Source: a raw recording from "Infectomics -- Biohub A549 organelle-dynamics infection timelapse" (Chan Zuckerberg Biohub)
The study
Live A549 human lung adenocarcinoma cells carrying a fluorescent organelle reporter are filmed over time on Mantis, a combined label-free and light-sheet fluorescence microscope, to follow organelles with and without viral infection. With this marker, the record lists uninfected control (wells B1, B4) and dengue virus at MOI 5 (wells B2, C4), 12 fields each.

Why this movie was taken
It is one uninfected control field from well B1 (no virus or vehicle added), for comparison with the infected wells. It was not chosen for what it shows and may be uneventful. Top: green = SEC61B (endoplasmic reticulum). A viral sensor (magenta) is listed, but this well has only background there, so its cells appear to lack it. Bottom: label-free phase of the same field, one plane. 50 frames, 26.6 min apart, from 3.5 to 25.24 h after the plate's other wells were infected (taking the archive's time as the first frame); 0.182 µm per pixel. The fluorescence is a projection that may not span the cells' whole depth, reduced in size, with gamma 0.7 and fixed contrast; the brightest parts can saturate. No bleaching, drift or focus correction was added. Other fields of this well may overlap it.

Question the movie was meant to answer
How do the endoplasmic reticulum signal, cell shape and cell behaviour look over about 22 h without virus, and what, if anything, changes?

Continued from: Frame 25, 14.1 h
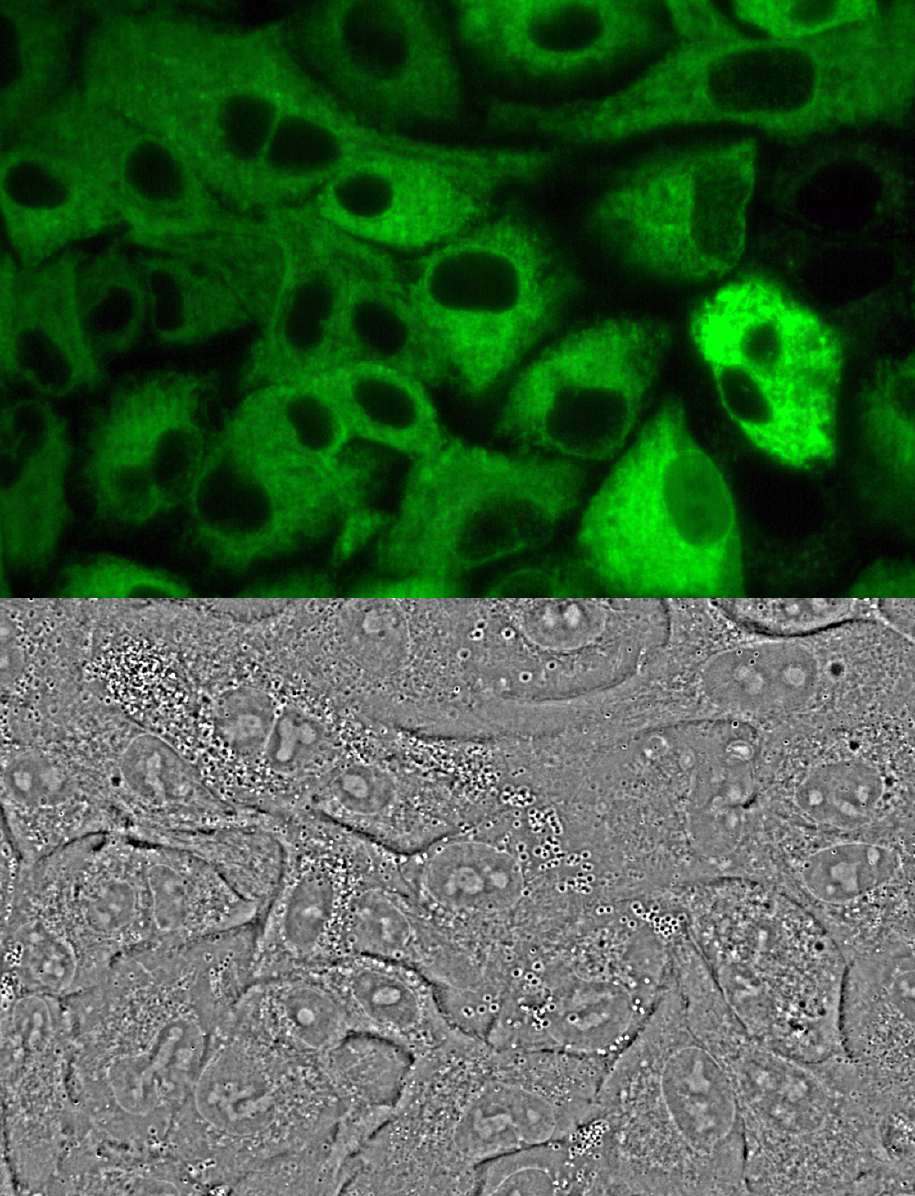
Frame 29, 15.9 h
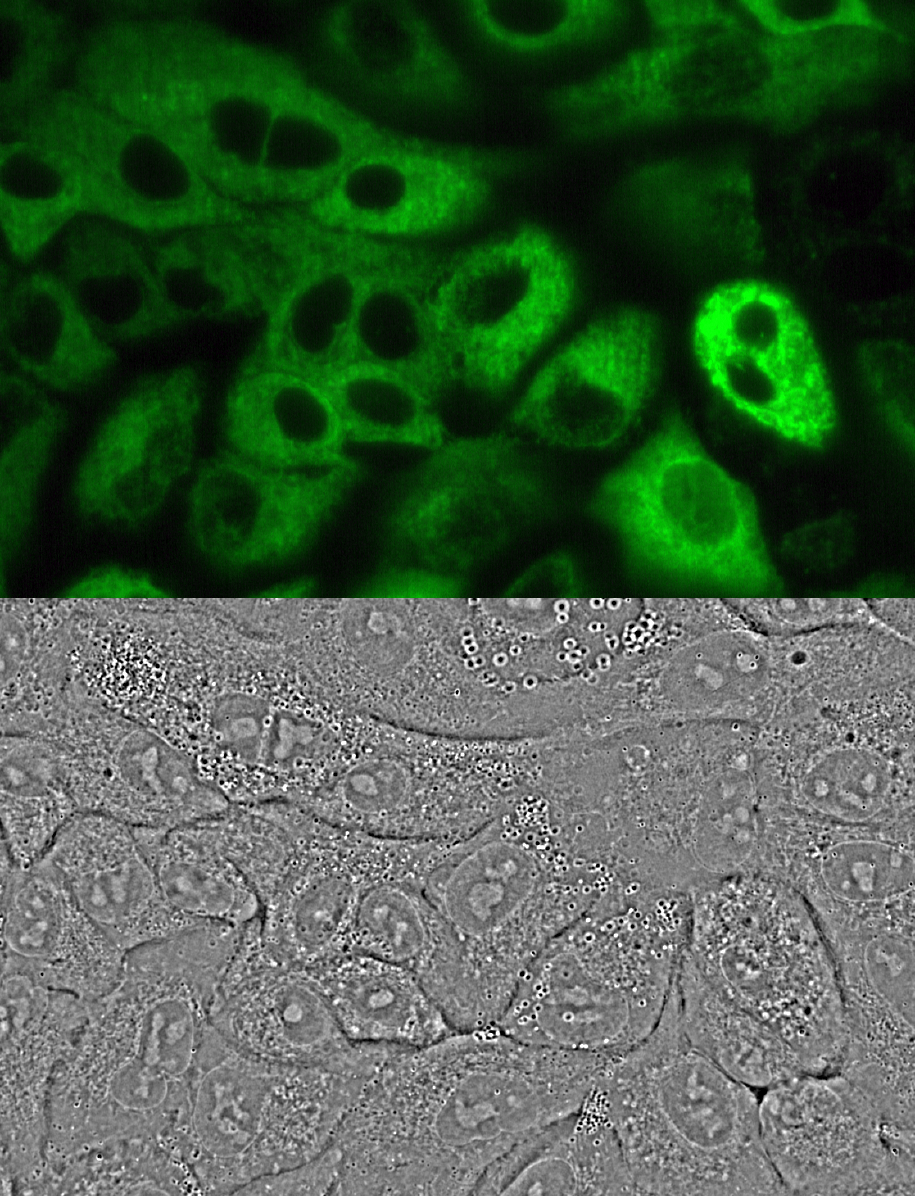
A third cell divides, the weakly labelled neighbour beneath the brightest cell. It is flat with a clear nucleus through 14.6 h, a smooth sphere by 15.0 h, and two bodies by 15.5 h, so rounding and most of separation took under an hour. One daughter already lies flattened against the brightest cell while its sister is still round; by 15.9 h both are spreading, though their contact remains tightly drawn.

The upper central cell gives up its point again: its nucleus tilts and its dense ER gathers along the side facing the lower central cell. In that lower cell, dense ER fills the cleft between the nucleus and its side lobe, and the cleft deepens by 15.5 h. The lobe was there before, so any pressure from the ER would be reshaping an existing fold rather than making one.

Large refractile vesicles increasingly ring the nucleus of a cell at the upper border. The same cell was full of them at 3.5–7.0 h and showed few at 11–14 h, so they are probably returning to the single phase plane or moving inward rather than newly forming.

At 15.9 h several flat cells dim abruptly and their nuclei veil, yet phase shows them intact; a focal shift is likelier than ER loss.

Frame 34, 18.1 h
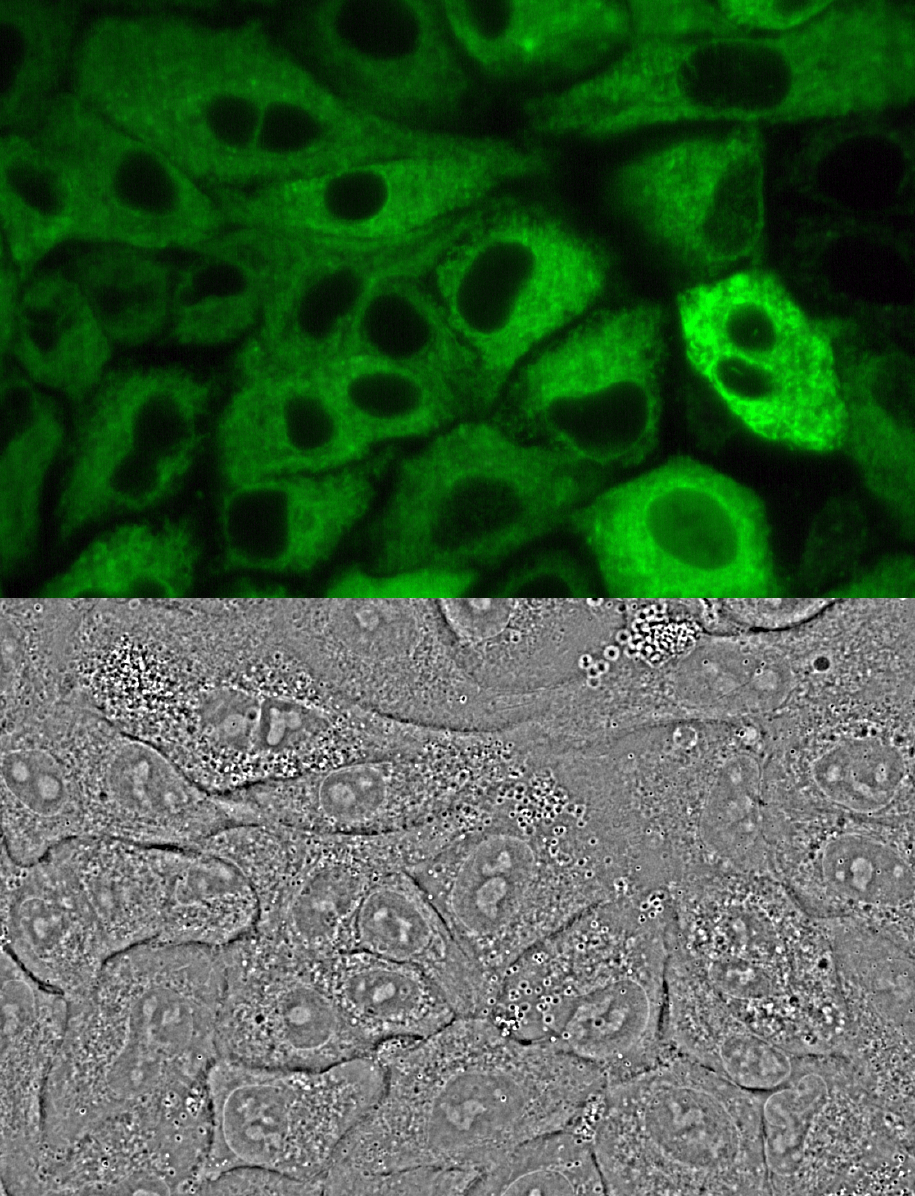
No new cell enters mitosis, and the third division finishes: both weakly labelled daughters below the brightest cell flatten and by 18.1 h have distinct nuclei in phase, one of them deeply folded, consistent with envelopes re-formed from ER membrane. The flat cells that dimmed at 15.9 h regain their SEC61B signal and dark nuclei by 16.4 h, strengthening the case for a focal shift.

In the upper-border cell, the vesicles ringing the nucleus gather to one side from 16.8 h and form a compact cluster by 17.7 h, while the nucleus shifts the opposite way. Microtubule motors may be pulling them together, though cell movement could also sweep them there.

In the lower central cell, the nucleus's side lobe stands out most sharply around 16.8 h, then broadens into a saddle that still cups the dense ER. The lobed nucleus may be deforming under a changing load or turning in the optical section. The bright lower cell loses its point and becomes blunt and polygonal by 17.7 h, probably by retracting its protrusion. The brightest cell turns ragged again.

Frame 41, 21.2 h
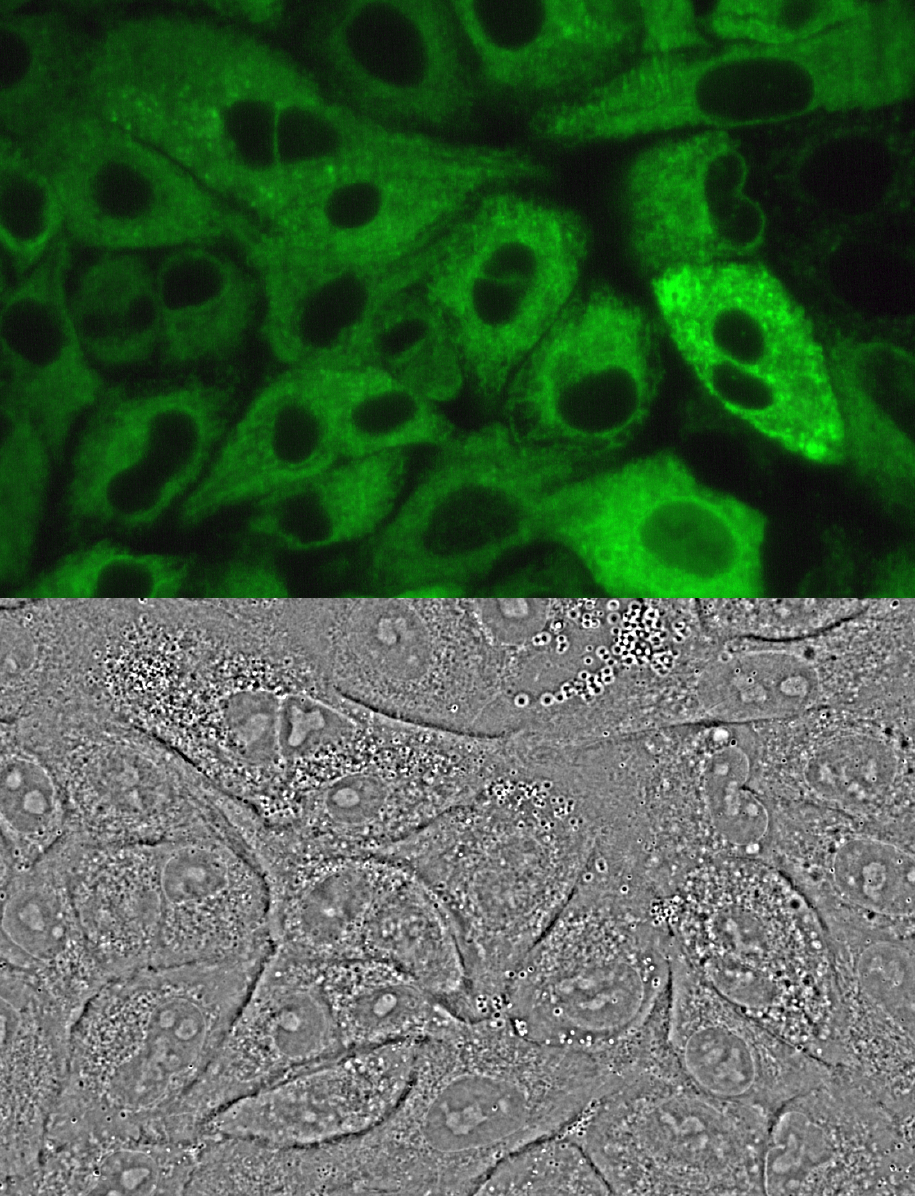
The upper central cell probably enters prophase. Its nucleus, hollowed on the side facing the dense ER, still has clear nucleoli at 20.3 h; they are gone by 20.8 h, and by 21.2 h a SEC61B line crosses the nucleus. Loss of nucleoli with an infolding envelope is what early mitosis looks like in other cells, where microtubules pull furrows into the envelope before it opens. The small cell to its left may be following: its ER-free nuclear area, about 97 µm² at 20.8 h, shrinks to a narrow bar by 21.2 h, and phase shows coarse granules in place of nucleoli.

Other nuclei change shape without mitotic signs. In the lower central cell, the side lobe is sharply notched at 20.8 h and the nucleus looks oval 27 min later, too fast for much envelope growth; the lobe has probably turned out of the optical section or relaxed. The nucleus beside the weakly labelled cell near the former bare patch pinches into two lobes under a crisp SEC61B rim, keeping its nucleoli; it showed the same outline early on.

The brightest cell smooths and stretches into a lens from 19.5 h, again ending a ragged phase. The upper-border vesicle cluster loosens from about 19.0 h and scatters, so that gathering was reversible.

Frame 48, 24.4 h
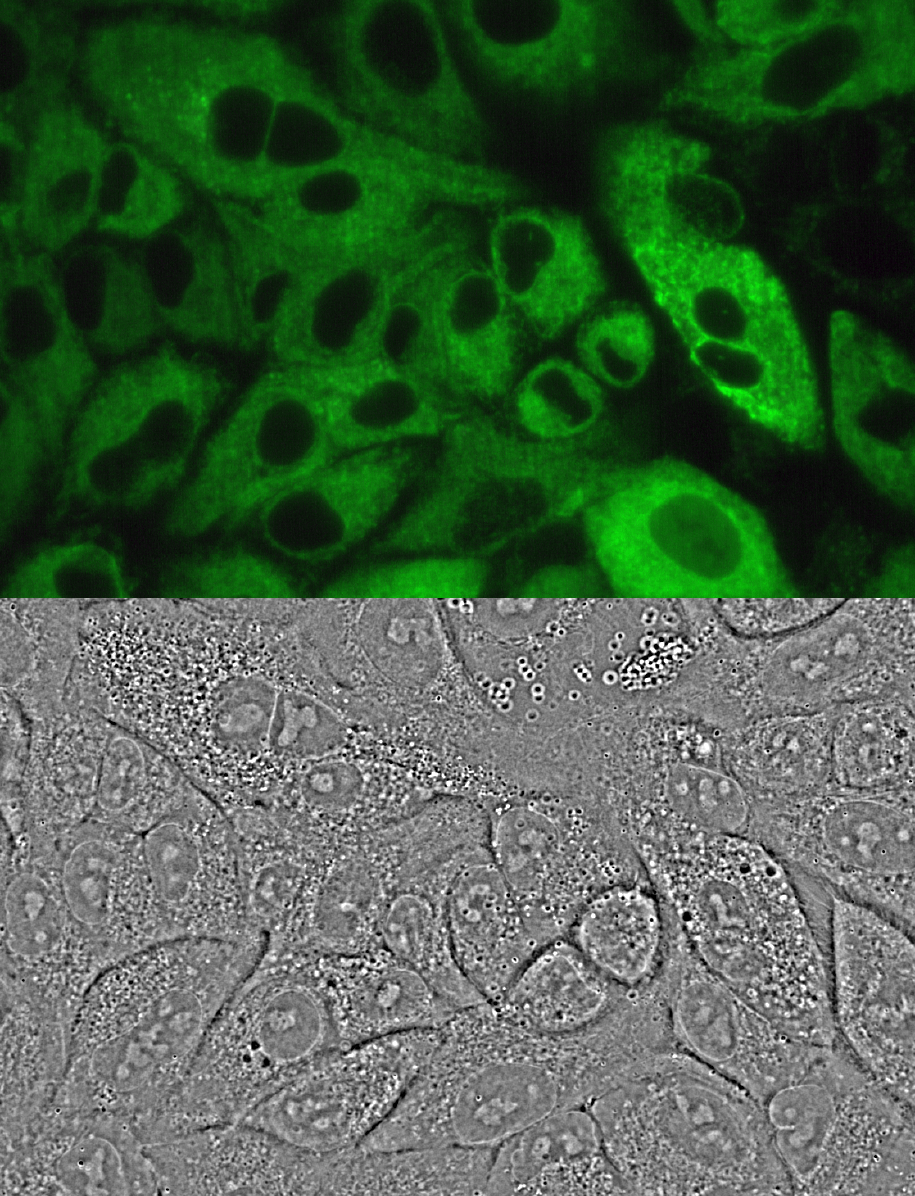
Division now comes in a burst, and ER is parcelled between daughters each time. The upper central cell is a sphere by 21.7 h, with an irregular ER-free centre as expected around chromosomes, and two round daughters by 22.1 h, bearing out the prophase reading. The lower central cell keeps an intact nucleus through 23.0 h, loses it in a contracted wedge by 23.5 h, and is cleaving by 23.9 h. By 24.4 h its round daughters show compact ER-free bars, probably still-condensed chromatin being re-enclosed by ER.

A cell near the left border is a sphere with a narrow ER-free bar at 21.7 h, divides by 22.1 h and respreads. A weakly labelled cell by the former bare patch contracts at 21.7 h, is two round bodies at 22.1 h and shows two nuclei by 22.6 h. The small cell left of the upper central cell rounds at 21.7 h; the nucleus that re-forms covers about half its former area, so it probably divided, though its sister is hard to follow. A cell at the lower border also rounds at 21.7–22.1 h, mostly out of view. At the right border, a cell flat and nucleated through 23.9 h has drawn into a wedge with a ragged ER-free centre by 24.4 h, probably the next to divide.

By 24.4 h the upper central daughters have flattened and regained distinct nuclei. The clustering could be chance or shared cell-cycle timing; no death is visible.

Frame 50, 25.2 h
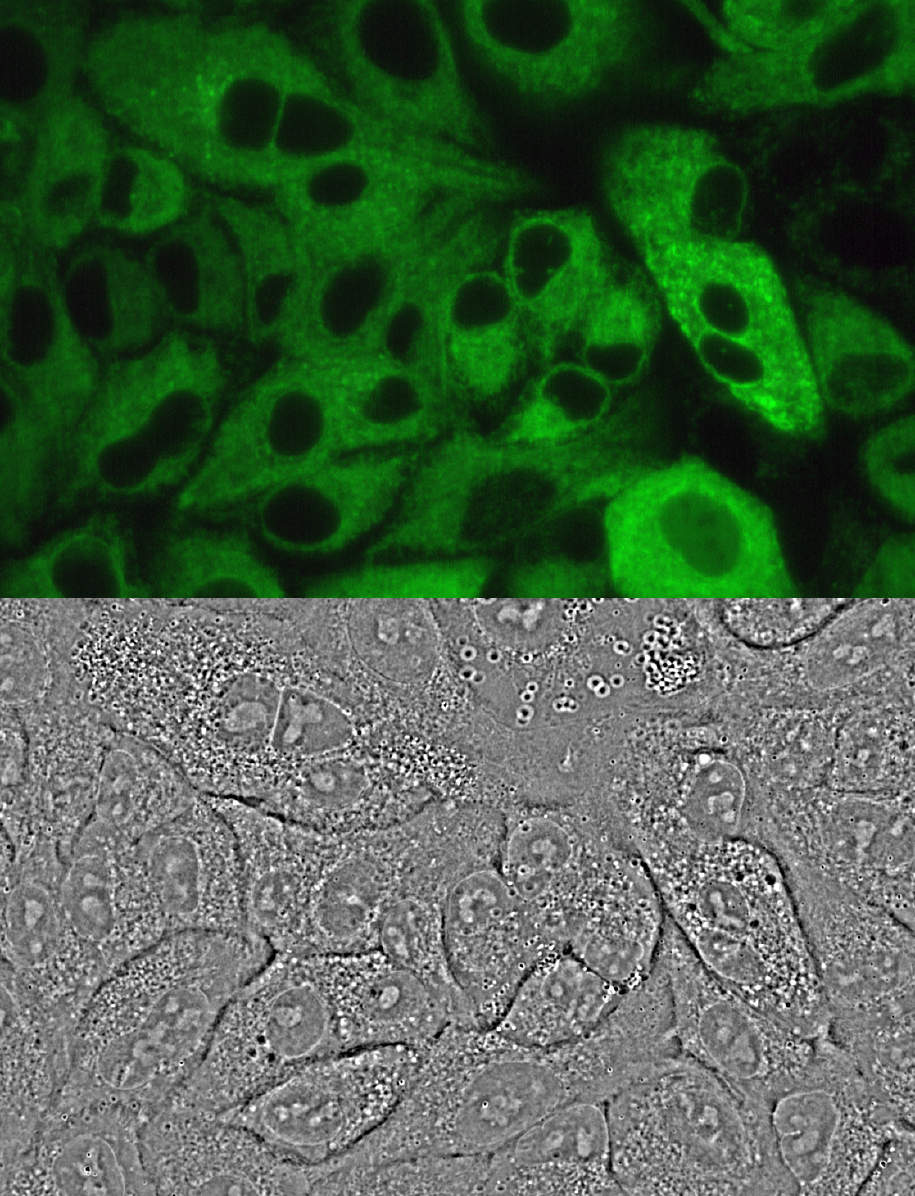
The right-border cell divides: the wedge of 24.4 h is two separate bodies by 24.8 h, so separation again fell within one frame interval. By 25.2 h one daughter is spreading around a re-forming nucleus while the other is still round.

The lower central cell's daughters leave mitosis and rebuild interphase nuclei. Their compact ER-free bars broaden by 24.8 h into larger, rounder spaces under a crisp SEC61B rim by 25.2 h, which supports the chromatin reading. In dividing cells generally, ER membrane seals around the chromosomes, then nuclear import swells the nucleus as chromatin decondenses. Both daughters spread over the same interval. Their nuclei lie near the shared contact, with dense ER on the far sides, probably because the ER stays gathered around the former spindle poles.

The older upper central daughters are further along: one folded nucleus rounds out, though small SEC61B spots inside suggest leftover envelope folds. The nucleus above the brightest cell loses its veil and narrows, from turning or a focal shift.

Through 25.2 h the uninfected sheet shows no clear death and no sustained change in ER layout, only reversible reshaping and repeated division. SEC61B brightness does change: the field average ends about 40% below its start.

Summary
The ER in these uninfected A549 cells is a continuous membrane system that moves with cell shape, probably along the cytoskeleton, and rebuilds the nuclear envelope after each division. SEC61B fills the cytoplasm and rims the nuclei throughout, though unevenly. From 4.4 to 20 h, cells repeatedly polarise and relax. The upper central cell's dense ER swings into a tail (6.2 h), encircles the nucleus (7.9 h) and gathers into a point again (14.1 h), probably through microtubules and actomyosin. A large vacuole swells from about 9 to nearly 12 µm, then collapses at 11.9–12.8 h.

Three spaced divisions (8.4–10.6, 12.4–14.1 and 15.0–18.1 h) precede a cluster from 21.7 to 25.2 h with five clear divisions: both central cells, one near the left border, one at the right border and one weakly labelled cell. A sixth, in the small cell beside the upper central one, is probable. Rounding clears ER from the chromosome region, daughters split within about one frame interval, and ER-rimmed nuclei return within roughly one to two hours. The sheet ends with more cells. Average SEC61B signal falls by about 40%, nearly all of it before 16 h.

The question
The movie answers this partly. Without virus, the ER keeps its basic layout from 3.5 to 25.2 h, while its local density, cell outlines and nuclear shapes change reversibly. Cells divide repeatedly, and I see no clear death. Frames at 6.2–7.9 h show reversible polarity, 8.4–10.6 h and 21.7–25.2 h show division, and 15.9–16.4 h show transient dimming and veiled nuclei, most likely from focus. The fade may be bleaching, reporter loss, spreading or focus. Average signal also fell in another field of this well (by about a quarter) but little in one of the other control well, so intensity is a weak readout. One field cannot show how typical the rest is or what dengue changes, and the ER's fine structure and full cell depth are not resolved.

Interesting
1. The upper central cell's nucleus flattens or hollows where it faces dense ER, on and off from 4.4 h until it enters mitosis near 21 h. Packed organelles or a centrosome-centred cytoskeleton may press on it. I am fairly sure of the association, not the cause. The lower central cell is weaker evidence: its notch is the cleft beside a nuclear lobe already present at 3.5 h, although dense ER does sit in it. Label lamin, centrosomes and microtubules, then depolymerise microtubules or inhibit myosin.

2. The vacuolated cell and the brightest cell keep paired nuclei from 3.5 to 25.2 h without dividing, while neighbours divide. In A549 cells, blocked cytokinesis activates p53 through the PIDDosome and limits polyploidy (PMC5287111), so arrest is possible; but in primary human fibroblasts, failed cytokinesis without drug damage did not cause arrest (PMC554097). With two cells over about one cycle, my confidence is low. Membrane and DNA labels would confirm binucleation, which matters because another pair of nuclear profiles here proved to be one lobed nucleus; p21 and cell-cycle reporters with longer filming would test arrest.

3. The large vacuole swells for hours, crumples within about an hour, and its cell survives. It may have drained, fragmented or fused with the surface. I am fairly sure it was lost, not how. Film LAMP1 and a fluid-phase dye in fast 3D; such vacuoles could otherwise be mistaken for viral effects.

